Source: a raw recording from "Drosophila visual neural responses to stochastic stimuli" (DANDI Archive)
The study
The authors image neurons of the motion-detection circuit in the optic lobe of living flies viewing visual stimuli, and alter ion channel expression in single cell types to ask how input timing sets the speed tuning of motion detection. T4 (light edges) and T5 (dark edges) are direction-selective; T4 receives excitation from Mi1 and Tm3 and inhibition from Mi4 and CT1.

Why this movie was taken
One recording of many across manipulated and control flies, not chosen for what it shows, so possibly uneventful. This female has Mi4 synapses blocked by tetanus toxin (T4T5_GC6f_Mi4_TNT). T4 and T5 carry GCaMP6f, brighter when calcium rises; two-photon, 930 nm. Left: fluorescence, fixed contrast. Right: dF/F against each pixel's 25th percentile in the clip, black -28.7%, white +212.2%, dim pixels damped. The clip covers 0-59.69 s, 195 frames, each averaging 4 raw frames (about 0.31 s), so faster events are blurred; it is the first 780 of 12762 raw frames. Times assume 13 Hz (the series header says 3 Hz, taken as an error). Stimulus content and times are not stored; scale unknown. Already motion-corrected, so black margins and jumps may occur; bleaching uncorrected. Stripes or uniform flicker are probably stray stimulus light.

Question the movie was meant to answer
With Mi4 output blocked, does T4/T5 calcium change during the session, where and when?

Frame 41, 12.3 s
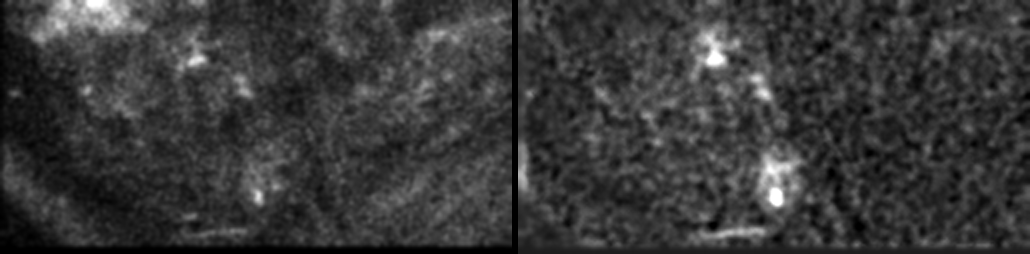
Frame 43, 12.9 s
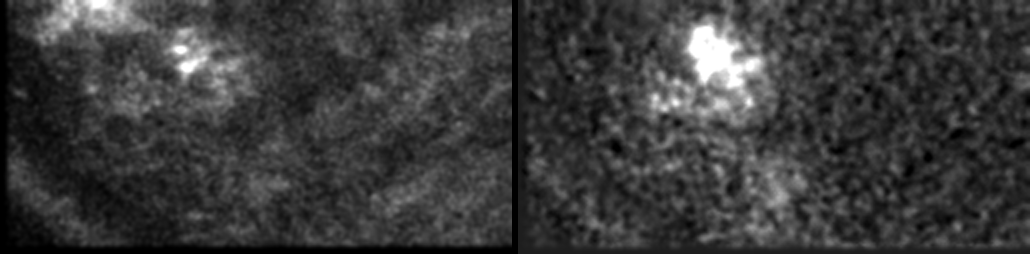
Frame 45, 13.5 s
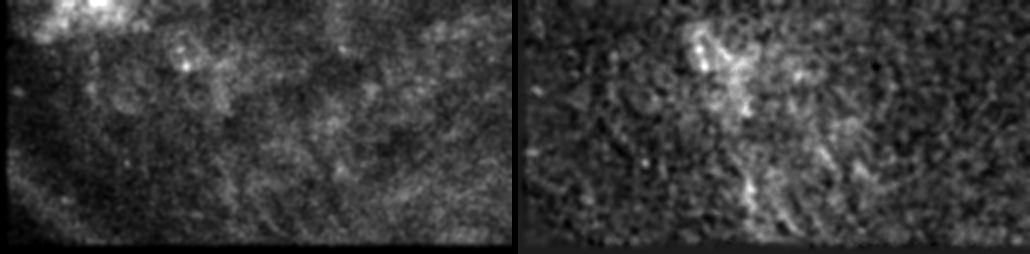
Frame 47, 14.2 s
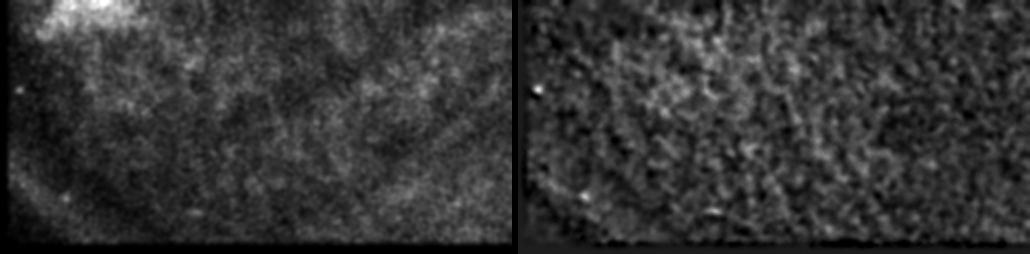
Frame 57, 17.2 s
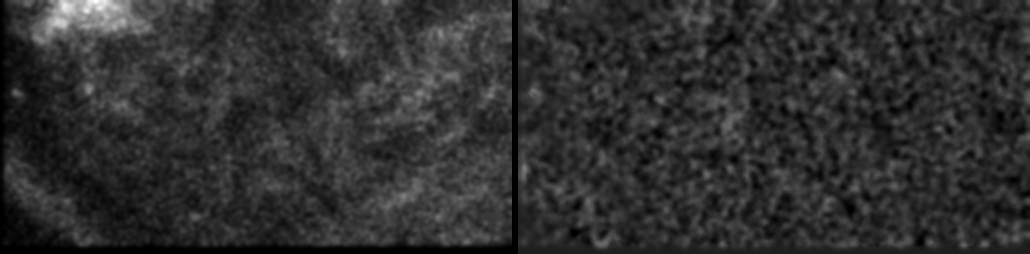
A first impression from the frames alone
T4/T5 activity crosses the same tissue twice, in opposite directions. Seen: from 12.9 to 13.8 s the active group next to the dense patch fades as weaker streaks rise toward the far half. From 35.1 to 37.2 s the centre of activity moves from the far half through the middle patch to an arbor on the dense-patch side, over about a quarter of the field. The arbor overlaps tissue that filled at 12.9-13.2 s. Established: T4/T5 are retinotopic, and each subtype prefers one direction. Inference: edges moved opposite ways across the same columns. If one cell group answered both, the plane either mixes subtypes or direction selectivity is incomplete, and the latter would matter with Mi4 output blocked. The first passage is short, and two distant clusters lit together at 12.3 s, so it is the weaker of the two.

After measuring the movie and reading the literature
Fly motion cells light up in both directions
Twice in one minute, activity in a fly's motion-sensing cells spread across the same brain region, in roughly opposite directions; two comparison flies without the toxin show this more clearly, so it most likely reflects edges moving different ways on a screen, though no record of the screen exists.

T4 and T5 cells form a map of the visual field, and each subtype prefers one direction (established). An edge crossing the screen should make activity cross the tissue; an edge going the other way should make it return. The reader saw two such passages in one fly with Mi4 output blocked, and asked whether the same cells answered both.

The limits come first. This is one pair of bouts in one fly, without a stimulus log. Taken over the whole field, the second bout's order does not pass a smooth spatial null (p about 0.4), and the first explains little of the timing (R2 0.08-0.14). Within the middle neuropil the reader pointed to, both are ordered. From frame 43 to 46 activity moves away from the dense patch over about 0.8 s; from 115 to 122 it moves toward it over about 2 s. There R2 is 0.52 and 0.88, and the directions lie about 145-150 degrees apart. That box was chosen afterwards. The first bout opens with two distant clusters, so it is the weaker, as the reader said. Tissue movement does not explain either.

Control flies give most of the meaning. Both controls sweep one way at about frames 40 and 80 and back along the same axis at about 110 and 150, in 8 of 8 bouts, with closely matched timing (r = 0.87). One more Mi4 fly shows opposed sweeps; the CT1 fly does so weakly, and the third Mi4 fly does not. Opposed passages therefore need no toxin. That the main fly saw the same sequence is plausible, but its timing match is only suggestive.

Whether one cell answered both directions is untested. The shared area only marginally exceeds chance. Fine texture repeats within a bout and hardly between bouts, which would fit different interleaved processes; yet in the controls this measure does not follow direction, as some same-direction pairs differ and some opposed pairs repeat. An index of unequal response is slightly lower here than in controls, but the second Mi4 fly lies among the controls and the index does not isolate direction. I draw no conclusion about selectivity or Mi4.

T4/T5 subtypes with retinotopic maps covering overlapping visual space are in print (PMC8769539), and four-direction edges open T4/T5 recordings in another study (PMC13211874). The source paper could not be opened. The best reading is ordinary motion-circuit behaviour, about 75% likely.

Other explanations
1. Incomplete direction selectivity in single T4/T5 cells because Mi4 is blocked (about 5%). The deciding tests (single-cell regions with a known stimulus, ON and OFF edges separated, raw 13 Hz) cannot be run here. For: 51% and 43% of each bout's pixels are shared; median |A-B|/(A+B) in this fly is 0.53-0.60, below opposed bouts in other5 (0.59-0.73) and other6 (0.80-0.97). Against: the other Mi4 fly measured gives 0.61-0.66, inside the control range; same-direction bouts in other5 give 0.54-0.58, so the index does not isolate direction; control pairs share area too (other5 53%, other6 25% of the smaller mask). Fine texture does not repeat in this fly, but that test does not settle it: same-direction control pairs also give low values (-0.03 to 0.07), while some opposed pairs in the controls repeat more (other6 0.40 and 0.20; other5 0.46 after a small shift).

2. Bout 1 is two local responses, or light and dark edges answered by T4 and T5 in turn, not a directed sweep (about 15%, for bout 1 only). For: separate clusters and whole-field R2 of 0.08-0.14. Against: ordered within the middle box (R2 0.52).

3. Movement, registration or averaging artefact (below 3%). Against: small shifts, same result unregistered.

4. Spontaneous travelling activity (about 3%). Against: shared epochs in the two controls; the main fly's timing match is not firm enough to exclude it alone.

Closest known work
Nearest: PMC8769539 (opened, passages): GCaMP6f in T4/T5 axon terminals, ON and OFF edges in eight directions, retinotopic tuning maps, and subtypes covering overlapping regions of visual space. Same: retinotopy and differently tuned subtypes covering the same visual field. Differs: known stimulus, analysis by tuning rather than by sweep timing, and no Mi4 block appears in the passages read. Left as new: nothing established; only a raw example of the expected behaviour in a Mi4-TNT fly.

PMC13211874 (opened, passages): T4/T5 recordings always began with ON and OFF edges in four directions for ROI selection, the kind of stimulus inferred here; its discussion says C2 suppresses null-direction responses in T4 and cites Mi4 as a suggested null-direction suppressor. Differs: other cell types blocked, separate study.

PMC5047565 (opened, passages): T4/T5 terminals respond to four cardinal directions in separate sublayers. Differs: gratings; no sweep timing in the passages read.

PMC5582866 and PMC4978522 (search abstracts only): preferred-direction enhancement and null-direction suppression in T4/T5.

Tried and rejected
Permutation p-values of the plane fits treat neighbouring blocks as independent; replaced by a spatially smooth null, under which whole-field bout 2 no longer passes, while the middle box does. Movement as the cause: rejected by shift sizes, the unregistered repeat and tissue tracking in the controls. First selectivity index for the main movie: dropped, as its baseline was treated differently; redone with matched baseline and noise floor. Pixel overlap as proof of shared cells: rejected. Fine texture as proof of different cells or of direction: rejected, since control pairs do not follow direction. Raw 13 Hz lags, stimulus logs and polarity: not available.

